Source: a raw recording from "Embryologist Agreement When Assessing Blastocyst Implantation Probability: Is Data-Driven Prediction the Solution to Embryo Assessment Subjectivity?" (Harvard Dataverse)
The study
The deposit holds time-lapse videos of human IVF embryos. Its spreadsheets show that embryologists and a model graded them for implantation probability, and that three embryologists also scored morphology. There are no treatment or control groups.

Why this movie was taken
It is one recording of the collection, not chosen for what it shows, and may be uneventful. Its grade and outcome are not given. One living embryo lies in a round microwell of a time-lapse incubator (EmbryoScope-type, inferred); the large ring is the well wall. Grey is label-free transmitted light at one focal plane, with no fluorescent marker. No stimulus or treatment is recorded; insemination method and culture conditions are unknown. 466 frames, about 15 min apart, run from 0.7 to 116.9 h on the instrument's clock (zero inferred to be insemination); frame 100 = 25.4 h, 200 = 50.5 h, 300 = 75.4 h, 400 = 100.4 h. Pixel size is not recorded. The 684 source frames were resampled to even steps; a later stretch without an embryo was cut. Corner labels were blanked, and the compressed video was shrunk, with fixed contrast and no registration. Abrupt whole-field shifts in position, focus or brightness are probably instrumental.

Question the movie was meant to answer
How does this embryo's appearance change over time, and what could an observer use to grade it?

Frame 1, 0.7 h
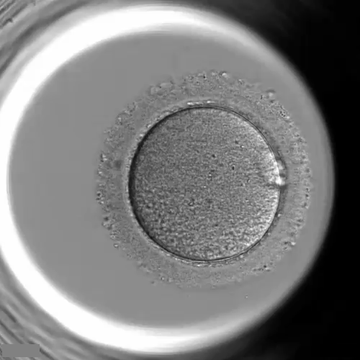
This is a single human egg at the start of development, a large cell stocked with maternal mRNA, proteins and mitochondria that must carry it through its first divisions. The zona pellucida, a glycoprotein coat with a ragged outer surface, surrounds it, and the cumulus cells are already gone. Stripping this early suggests sperm injection, although the method is not recorded.

In human eggs generally, sperm PLCζ triggers calcium oscillations that release cortical granules and let meiosis II finish. A second polar body is then extruded, two pronuclei form and later break down, and cleavage begins. The embryo's own genome takes over mainly around the four- to eight-cell stage, before compaction and blastocyst formation. The recording will show whether and when this embryo passes these steps, and how evenly it divides, which is what graders use.

At 0.7 h the egg is one round, undivided cell with no pronucleus visible, as expected this soon. It nearly fills the zona, leaving almost no perivitelline space. Its cytoplasm is finely granular, coarser on one side, without obvious large vacuoles. A small refractile body at the egg's edge is probably the first polar body, pressed into the narrow gap; an injection mark or debris is possible. Fertilisation cannot yet be confirmed.

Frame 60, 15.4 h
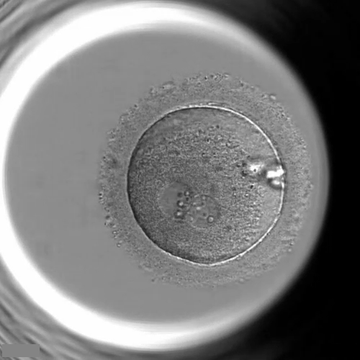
The egg has been fertilised and is now a zygote with two pronuclei, one presumably maternal and one paternal. Meiosis II finishes first: between 2.2 and 2.4 h a new mottled body bulges from the cortex beside the first refractile one and lengthens over the next hour, so it is most likely the second polar body. One small pronucleus appears near the egg's centre at about 7.0 h and a second, smaller one beside it by 7.4 h, once nuclear envelopes have formed around both chromosome sets. Both then swell, as expected while they import protein and replicate DNA, and drift together away from the polar bodies. In other zygotes, microtubules and dynein draw them together.

By 15.4 h nucleolar precursor bodies in one pronucleus line up at the shared border, while those in the other stay scattered. In human zygotes, chromatin gathers with these bodies at the interface before division.

Granular cytoplasm has withdrawn from part of the cortex, leaving a clear halo, probably because mitochondria and other organelles moved inward. The refractile material at the edge forms separate bodies, probably both polar bodies. Two pronuclei and a second polar body support normal fertilisation; both envelopes remain intact.

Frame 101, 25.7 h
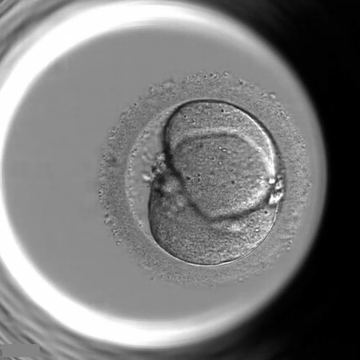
The zygote has completed its first mitosis and is now a two-cell embryo. The pronuclei stay side by side through 21.9 h, and by 20.7 h some precursor bodies in the second have also gathered toward the shared border. At 22.2 h only one faint pronucleus is clear and its nucleolar bodies have gone, as expected when CDK1–cyclin B activity rises and chromosomes condense. Both envelopes have gone by 22.4 h, and the clear cortical halo has filled in, so organelles have probably redistributed.

About two and a quarter hours later the cell indents at 24.7 h, and two complete cells are present by 24.9 h, a typical time for human embryos. An actomyosin ring presumably cut the cell; unlabelled imaging cannot show the spindle. The two cells overlap in this view, which produces the central outline. They look roughly equal, with no clear nuclei yet. One end of the furrow lies by the refractile polar body material. Small bodies appear at the opposite end of the cleft only after the cut, from about 25.4 h, and are probably fragments; a perivitelline space has opened beside them. Division timing, symmetry and this limited fragmentation can all be graded.

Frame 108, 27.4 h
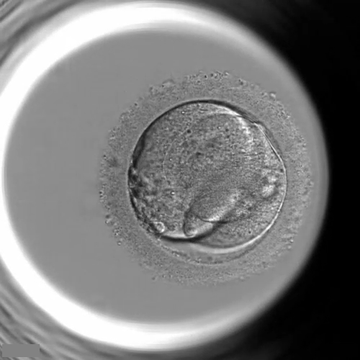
The embryo's blastomeres are shifting and probably settling against each other after cytokinesis, with no sign of another division. Little moves before 25.9 h. By 26.2 h the upper cell bulges toward the cleft, and by 26.7 h it has largely filled the side space. A narrower gap then opens below the lower cell. The overlap between the cells tilts and narrows, so they have probably rolled past each other inside the zona. Falling cortical tension after division, together with early adhesion, could also let them flatten together, but rotation alone could explain much of this.

The fragments at the cleft first form a larger cluster, then lie pressed along the zona. Some may have been taken out of view or reabsorbed, which cannot be told here. A second faint arc inside the upper cell is probably the hidden edge of its neighbour, since no furrow has formed since the two cells separated. No nucleus is clear. Because overlap changes apparent size, symmetry is hard to grade now.

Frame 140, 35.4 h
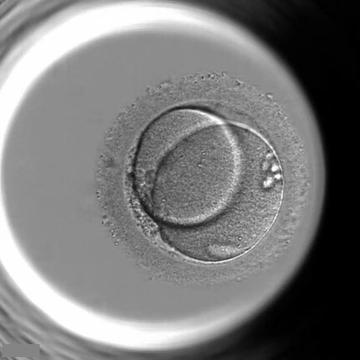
The embryo is in the long two-cell interphase, with no cleavage over these eight hours. Two complete outlines now cross, making a third blastomere unlikely. The cells shift most before 30.2 h, opening a gap at the zona, then largely keep their places. The upper blastomere, angular at 30.2 h, rounds into a smooth oval by 35.4 h, probably as its actomyosin cortex regains even tension; early mitotic rounding is possible but unproven.

The cytoplasm goes from coarse and patchy to finely uniform, as if organelles were dispersing, although a focus change could contribute. A pale patch in the overlap around 31.4 h may have been a nucleus, but none is clear now. The refractile cluster persists at the lower cell's edge, and granular fragments remain along the opposite zona. A pale lens at the lower edge is probably a flattened fragment.

The lower cell looks somewhat larger, so equal cleavage is now less certain. A second division soon would be normal timing.

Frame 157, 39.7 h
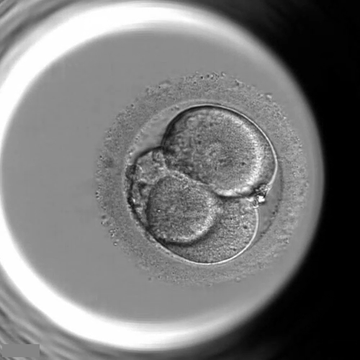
The embryo has passed through its second round of cleavage and now has four cells. The lower blastomere, which looked larger, furrows at 35.7 h and splits first, giving three cells by 35.9 h; the upper one follows between 36.4 and 36.7 h, and its daughters are the front upper and front lower cells. About 11 hours in the two-cell stage and roughly three quarters of an hour between the two divisions are normal, well-synchronised timings. The smooth rounding and finely uniform cytoplasm at 35.4 h now look more like preparation for mitosis.

The refractile cluster ends up at the lower cell's cleavage cleft, as expected if it includes polar bodies, near which early furrows often pass.

The daughters then roll and press together until the upper pair almost completely overlaps. A pale round area in the front upper cell from 37.7 h is probably a re-formed nucleus. Granular fragments collect between the cells and the zona, and may have been shed during division. The lower front cell looks smaller, but overlap and tilt make true asymmetry uncertain.

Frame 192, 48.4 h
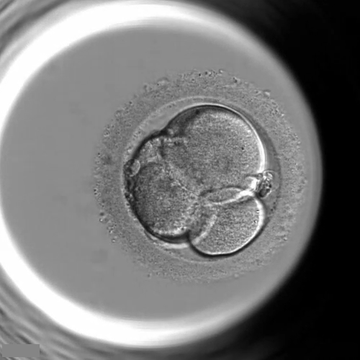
The embryo spends most of this interval in four-cell interphase, then the large lower blastomere divides, giving most likely five cells. Until 44.2 h the blastomeres mainly slide and flatten: the front upper cell uncovers part of its neighbour, and a lobe of one of the upper pair spreads toward the fragments. By 45.4 h the lower cell shows a smooth, nearly complete round outline, consistent with mitotic rounding. Between 46.4 and 46.7 h it is replaced by a much smaller round cell, a gap opens beneath the zona, and a new arc beside the front lower cell marks a sister partly hidden behind it. So abrupt a change after rounding favours division over rolling, and ten hours after the second cleavage is normal timing.

The upper pair shows no clear division, so the third round is asynchronous. The front lower cell broadens into the fragment-filled space, more likely by flattening and tilting than growth, since cleavage-stage embryos do not grow. The fragments look compressed or covered rather than demonstrably reabsorbed.

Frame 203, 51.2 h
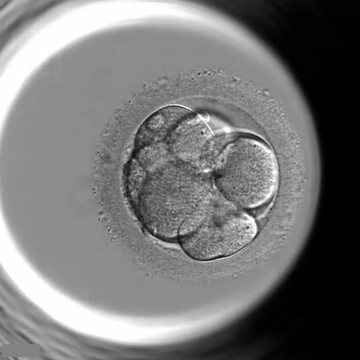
The embryo continues an asynchronous third round of cleavage, and both upper cells probably divide. Until 49.7 h the large front upper cell gradually uncovers its rear neighbour and becomes rounder, consistent with rising cortical tension before mitosis. By 49.9 h the rear cell's place is taken by a mottled cell on the upper side and a separate outline behind the front cell, so the rear cell has probably divided, although the cells also shift. The refractile cluster moves from the zona side onto the lowest cell and drops out of focus there.

The front upper cell is still one large oval at 50.7 h and broadens by 50.9 h. By 51.2 h it has been replaced by a distinctly smaller round cell, with another rounded cell newly visible between it and the mottled one, so it has most likely divided too. About seven cells would fit these three divisions and suit this age, though overlap keeps the count provisional.

The large front lower cell has not yet divided, leaving blastomeres unequal, as expected during asynchronous cleavage. Small bodies along the zona could be fragments or cell lobes, which complicates grading.

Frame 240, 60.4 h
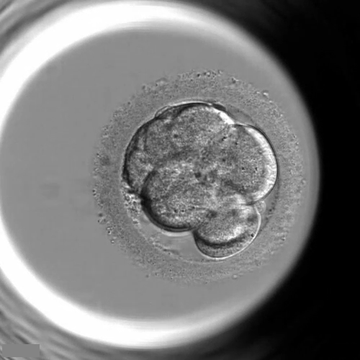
The embryo probably completes its third cleavage round at the start of this interval, and one cell probably begins the fourth at its end. Between 51.2 and 51.4 h the large front lower blastomere is replaced by a smaller front cell overlapping another behind it, so it has probably divided. Roughly seven or eight cells is likely, a normal number for this age, but overlap prevents a firm count.

The cells then mostly hold their places until 57.4 h, as expected in interphase, and a pale round area in the upper cell around 54.2 h is probably a nucleus. From about 57.9 h the lowest cell rounds up until its smooth, complete outline reaches the centre, consistent with mitotic rounding. Between 60.2 and 60.4 h two smaller overlapping outlines replace it, so it has probably divided, about 13.5 hours after its own birth. At the same moment the rear lower cell leaves view, opening a gap beneath the zona, probably because the cells rolled.

Borders among the upper cells have become less distinct, which overlap could explain as well as early E-cadherin adhesion, and the lobed outline shows that compaction is not established. Granular fragments persist along the zona.

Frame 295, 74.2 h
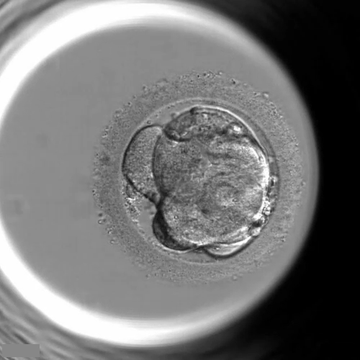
The embryo is compacting, but only partly and not in one step: most blastomeres have merged into one tight mass while a few cells or large fragments stand outside it. Cells first round up, and by 64.9 h distinct blastomeres bulge from a lobed cluster. New cell outlines appear abruptly in the lower gap by 62.4 h, probably through division.

From about 65.9 h the outline smooths, and by 67.9 h many internal borders are lost. In other embryos, E-cadherin contacts and actomyosin tension at the free surfaces pull cells together this way. The mass then loosens: from 69.4 to 70.9 h several rounded cells bulge apart with sharp borders, before they merge again by 71.9 h. Such decompaction and re-compaction occurred in about 60% of human morulae in one series, sometimes with division (PMC9883889); whether cells divide here is unclear. The mass draws back from parts of the zona, and small round bodies, probably fragments or blebs, line its surface from about 68.9 h.

From 72.4 h a granular cell on one flank comes to stand apart, with smaller bodies at the upper and lower edges by 74.2 h. Weak adhesion or abnormal chromosomes might explain this, but rejoining remains possible. Compaction is fairly early; its completeness is gradable.

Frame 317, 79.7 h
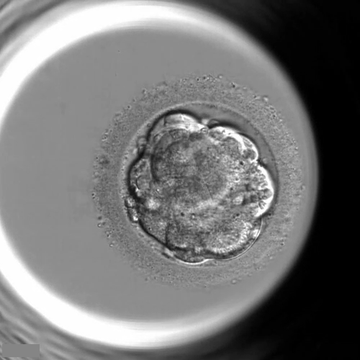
The embryo keeps compacting while most of its excluded material is drawn in or covered, but its outer cells then bulge again. The separate flank cell changes fastest: between 74.4 and 74.7 h two overlapping outlines, the lower one bearing a bleb, replace its single smooth one, so it has probably divided. By 75.2 h the upper part is continuous with the mass and only a smaller lower cell stays outside, which is reduced to a small lobe by 76.9 h. The cells may be spreading onto their neighbours by adhesion, which would favour the rejoining left open earlier, but rolling behind the mass is possible.

The upper cap also flattens into the mass, which pulls away from the zona there by 76.9 h, consistent with cortical tension. A clear bleb appears at that edge by 75.9 h, swells, then is no longer distinct at 79.7 h. Vesicle-like bodies gather in a lobe on the opposite flank, probably fragments or vacuoles.

By 79.7 h several rounded lobes replace the smoother contour. Cells rounding for mitosis or temporarily loosening contacts could explain this. No blastocoel is evident, and incomplete compaction remains gradable.

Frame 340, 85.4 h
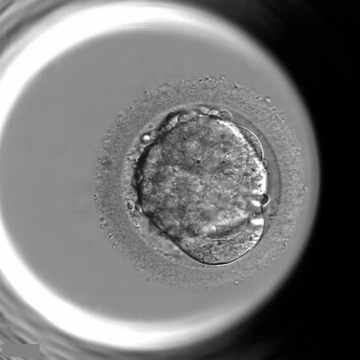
The embryo compacts again into a smoother mass, and some of its outer cells may be starting to flatten as an early epithelium. The lobes seen at 79.7 h subside from 80.7 h, and by 83.4 h most of the mass has one rounded contour, so their bulging was temporary. Renewed adhesion and cortical tension probably drew them in, although mitotic cells relaxing after division would look similar.

A thin-edged, granular cap at the lower flank, narrow at 80.7 h, enlarges steadily and by 85.4 h is separated from the mass by a crescent-shaped cleft. A smaller, clearer cap rises on the upper flank from about 83.4 h. In other embryos, outer cells seal with tight junctions and Na⁺/K⁺-ATPase draws in fluid, so the cleft could be early cavitation. An excluded cell or large bleb is equally possible, and the embryo has not expanded, so no blastocoel is established. Vesicles and fragments still line the edge, which remains gradable.

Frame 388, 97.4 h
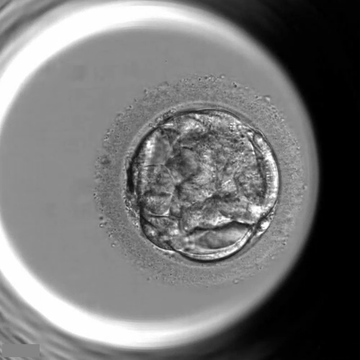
The embryo is starting to form a blastocyst: its outer cells are becoming an epithelium, probably the trophectoderm, and fluid seems to be collecting beneath them. Compaction loosens briefly first, as a rounded upper lobe and a deep flank cleft appear at 87.4 h. By 89.4 h the lower cap has spread along the edge and the upper cells have broadened.

At 91.4 h outer cells dome outward, with small clear slits between them and the granular interior. By 97.4 h they form a thinner, smoother rim filling most of the zona, above a large lens-shaped space at the lower edge and a clearer area on one flank. The cap at 85.4 h is therefore more likely an outer cell than an excluded one or a bleb.

In mouse embryos, Na⁺/K⁺-ATPase pumping and water entry open many small lumens that merge; separate spaces here fit that. Vacuoles remain possible for some. Fragments stay outside the rim, the zona is not clearly thinned, and no inner cell mass is distinct. Cavitation onset around 91–97 h is timely and gradable.

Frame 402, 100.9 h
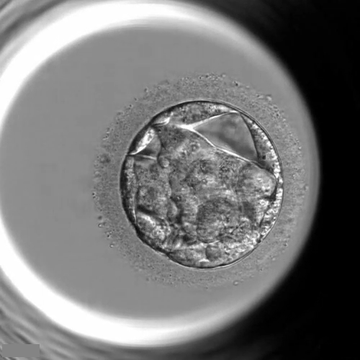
The embryo is now an early blastocyst: its fluid-filled space grows on one side, and its outer cells press against the zona. It widens by about 5–7%, mostly before 99.2 h, closing the remaining gaps and hiding or compressing the fragments outside the rim. That fits a trophectoderm sealed well enough to hold fluid under pressure, although the zona is not clearly thinned.

The large lens-shaped space persists at the lower edge until 99.7 h; rounded cells then close in on it from both sides, leaving a small gap by 100.4 h that is soon lost from view. Meanwhile, a space opens beneath the upper rim around 99.2 h and enlarges quickly until 100.4 h, with a smaller pocket on the neighbouring flank. In mouse embryos, connected lumens exchange fluid until one dominates, so fluid may have drained from one to the other; the cells converging over the lower space, or rotation, could also explain this.

Straight, taut borders around the upper cavity suggest stretched cells. The cavity fills well under half the embryo, and no separate inner cell mass can yet be graded.

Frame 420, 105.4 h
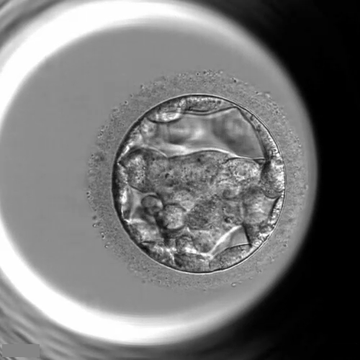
The early blastocyst briefly collapses, then reinflates beyond its earlier size, so its trophectoderm can reseal and keep pumping fluid. At 101.7 h the cavity already reaches along the upper side toward the flank pocket, as expected if small lumens are joining. Between 101.9 and 102.2 h the embryo shrinks by nearly a tenth in diameter, its cavity becomes a narrow slit, and a gap beneath the zona exposes the fragments, which were therefore compressed rather than lost.

This quick a loss suggests that fluid escaped through a transient break in tight junctions; cell division or actomyosin contraction could trigger this, but neither is visible. The cavity reopens by 103.2 h, the embryo nearly refills the zona by 103.9 h, and by 105.4 h it is about 5% wider than before, with the zona perhaps starting to thin. Most human blastocysts likewise re-expand within about three hours (PMC11247853).

Smaller spaces open on both lower flanks, probably separate lumens. Rounded bodies beside one could be loosely attached cells or fragments. The inner cells still form a broad, uneven mass, so the inner cell mass cannot yet be graded reliably.

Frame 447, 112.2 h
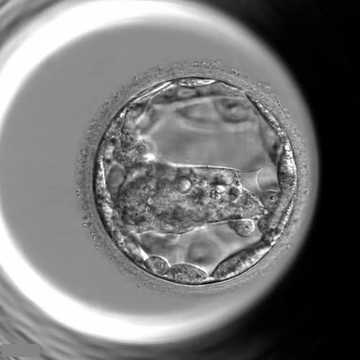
The embryo is now an expanding blastocyst: fluid pumped across its trophectoderm stretches the embryo and thins the zona. It widens by nearly a fifth, and the zona loses roughly a third of its thickness, which settles the earlier doubt about thinning. Growth is interrupted once: between 107.7 and 108.2 h the embryo narrows by about 4%, staying against the zona, and regains its width by 109.2 h, probably after a small leak or contraction. The trophectoderm therefore seems well sealed most of the time, and many of its cells are flattening into a thin rim, although a few still bulge inward at the lower edge.

The upper and lower-flank cavities both enlarge, and a third space opens on the far flank from about 109.7 h. They squeeze the inner cells into a compact band, broad at one flank and tapering at the other. This is probably the inner cell mass still tethered across the cavity, perhaps by trailing cells. The lumens that looked separate may already connect outside the focal plane.

From about 109.4 h rounded bodies appear at the band's lower surface, and by 112.2 h vesicles cluster in its tapering end; dying cells, blebs or trapped fragments could explain them. Expansion, cohesion of the inner mass and trophectoderm evenness are now gradable.

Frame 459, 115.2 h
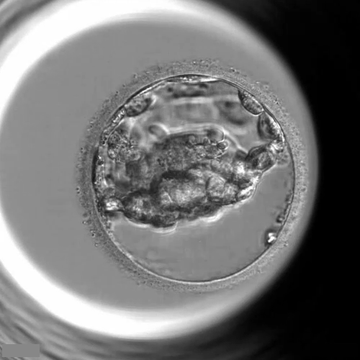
The blastocyst has collapsed again, more deeply than at 102.2 h, as its trophectoderm loses fluid and pulls away from the zona. Until 114.9 h it still widens slightly, by about 5%. A thin bridge still ties the tapering end of the inner cell band to the outer wall around 113.2–113.7 h, vesicles stay clustered in that end, and more rounded cells bulge from the lower rim. From about 114 h the band sags and the lower cavity narrows while the embryo stays fully expanded.

Between 114.9 and 115.2 h, within a quarter of an hour, the lower wall peels off and crumples against the inner cells. The lower cavity is lost and the upper one narrows, while the upper trophectoderm still lines the zona. The zona stays almost as wide and shows no breach, so the fluid probably leaked into the space beneath it through a failed junction, helped by elastic recoil or actomyosin contraction. Dividing or dying cells could have weakened the seal, but neither is demonstrated.

Small refractile bodies remain on the zona, probably left-behind fragments. The crumpled wall now hides the inner cell mass, so grading should wait for re-expansion, if it occurs.

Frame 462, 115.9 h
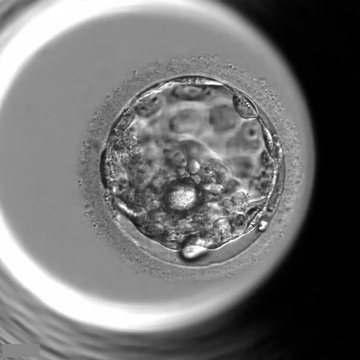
The blastocyst rounds up after its collapse and begins to refill, while the stretched zona recoils around it. Between 115.2 and 115.4 h the crumpled lower wall becomes a smooth curve as the embryo grows narrower but taller, so cortical tension probably reshaped it at first. It then enlarges slightly by 115.9 h and the upper cavity deepens, suggesting that the trophectoderm has at least partly resealed and is pumping again.

The zona narrows by roughly 8%, mostly in that first quarter-hour, and thickens again. Fluid leaked beneath it probably filtered out through this porous coat, so recoil as well as embryo growth narrows the gap. No breach is visible.

A refractile body projects from the lower wall at 115.4 h, then flattens as the gap narrows. It could be a bleb or an extruded cell, possibly near the leak. Polygonal trophectoderm cells now show across the upper cavity, but the lower cavity has not returned. A bright round body within the granular mass may be a rounded cell or vacuole; the inner cell mass remains ungradable.

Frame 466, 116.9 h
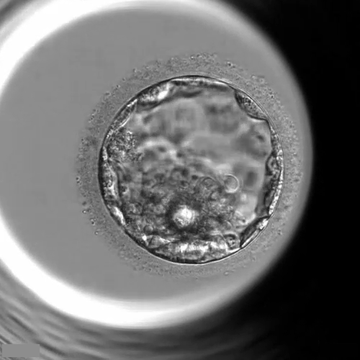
The blastocyst's trophectoderm has resealed and is pumping fluid again, bringing the embryo back against the zona less than two hours after its collapse. The lower gap closes mainly between 116.2 and 116.4 h. The zona stays nearly the same size, so the embryo is refilling it without yet restretching it.

The cavity extends down one flank, probably as fluid pressure pushes the granular inner mass aside. The cells of the lower rim flatten into a thick band with visible partitions. The refractile body there is pressed into or hidden by this band, so a rounded trophectoderm cell is as plausible as a bleb. Clear round bodies shift to the cavity margin and may be blebs, vacuoles or dying cells. The bright body within the mass persists.

Recovery from two collapses supports a functional epithelium. Expansion and trophectoderm evenness are gradable again, but the inner cell mass remains poorly defined. No hatching is seen, and implantation cannot be inferred from this recording alone.

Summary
A fertilised human egg divides without growing, then its cells adhere and build a fluid-pumping epithelium, the trophectoderm, around an inner cell mass. Here a probable second polar body emerges at about 2.4 h, two pronuclei are visible by 7.4 h and both envelopes are gone by 22.4 h. The first cleavage is complete by 24.9 h, and both daughters divide by 35.9 and 36.7 h, giving four cells. An asynchronous third round starts at 46.7 h and brings the embryo to roughly seven or eight cells by about 51.4 h, although overlap prevents a firm count; a further cell probably divides by 60.4 h.

The blastomeres compact from about 66 h, loosen at 69.4–70.9 h, merge again with some cells or fragments outside, loosen once more at 79.7 h and compact again by 83–85 h. Spaces appear beneath the outer cells at 91–97 h, probably as ion transport draws in water. In other embryos, E-cadherin, tight junctions and Na⁺/K⁺-ATPase support these steps; no molecule is visible here. The blastocyst collapses at 102.2 h, recovers, expands and thins its zona by 112.2 h apart from a brief 4% shrinkage at 108.2 h, collapses more deeply at 115.2 h, then refills by 116.9 h without hatching.

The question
The movie answers the question partly. It clearly shows the embryo pass from egg to expanded blastocyst. An observer could grade two pronuclei (15.4 h), pronuclear fading (22.4 h), timely and well-synchronised first and second cleavages (24.9 h; 35.9–36.7 h), the five-cell time (46.7 h), fragments and apparently unequal blastomeres (39.7 h), repeated loosening and incomplete compaction (70–80 h), cavitation (97.4 h), expansion and zona thinning (105.4–112.2 h), and collapse with recovery (102.2–103.9 h; 115.2–116.9 h). Trophectoderm evenness is gradable at the end: the rim is continuous but its cells vary in thickness. Later cell counts, true symmetry and inner cell mass quality remain uncertain in one focal plane. Chromosome content and implantation cannot be read, and its actual grade is not given.

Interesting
First, the two collapses differ in depth, yet each happens within a quarter of an hour and recovers within about two hours. The trophectoderm may leak when a cell divides or dies, then reseal. The collapses are certain, their cause is not. In one large series, repeated collapse after full blastocyst formation went with aneuploidy (PMC11247853), but the first collapse here precedes expansion, and one embryo cannot be classified this way. Tagged membrane and histone imaging in donated or mouse embryos, with a fluid tracer, could locate the leak.

Second, the flank cell outside the mass at 74.2 h probably divides by 74.7 h, and only a small lobe of it remains outside by 76.9 h. It could be a rejoining blastomere, perhaps chromosomally abnormal, or simply rolled from view. Confidence in division is moderate and in rejoining low to moderate. Three-dimensional lineage tracking and single-cell chromosome sequencing would tell.

Third, several spaces open around the inner cells, and one shrinks around 100 h as another grows. Lumens may exchange fluid until one dominates, as in mouse embryos, but cells converging on the shrinking space or rotation could mimic this. Confidence is moderate for multiple spaces and low for exchange. Optical sectioning with a fluid dye, with and without Na⁺/K⁺-ATPase inhibition, would test connection and pumping.

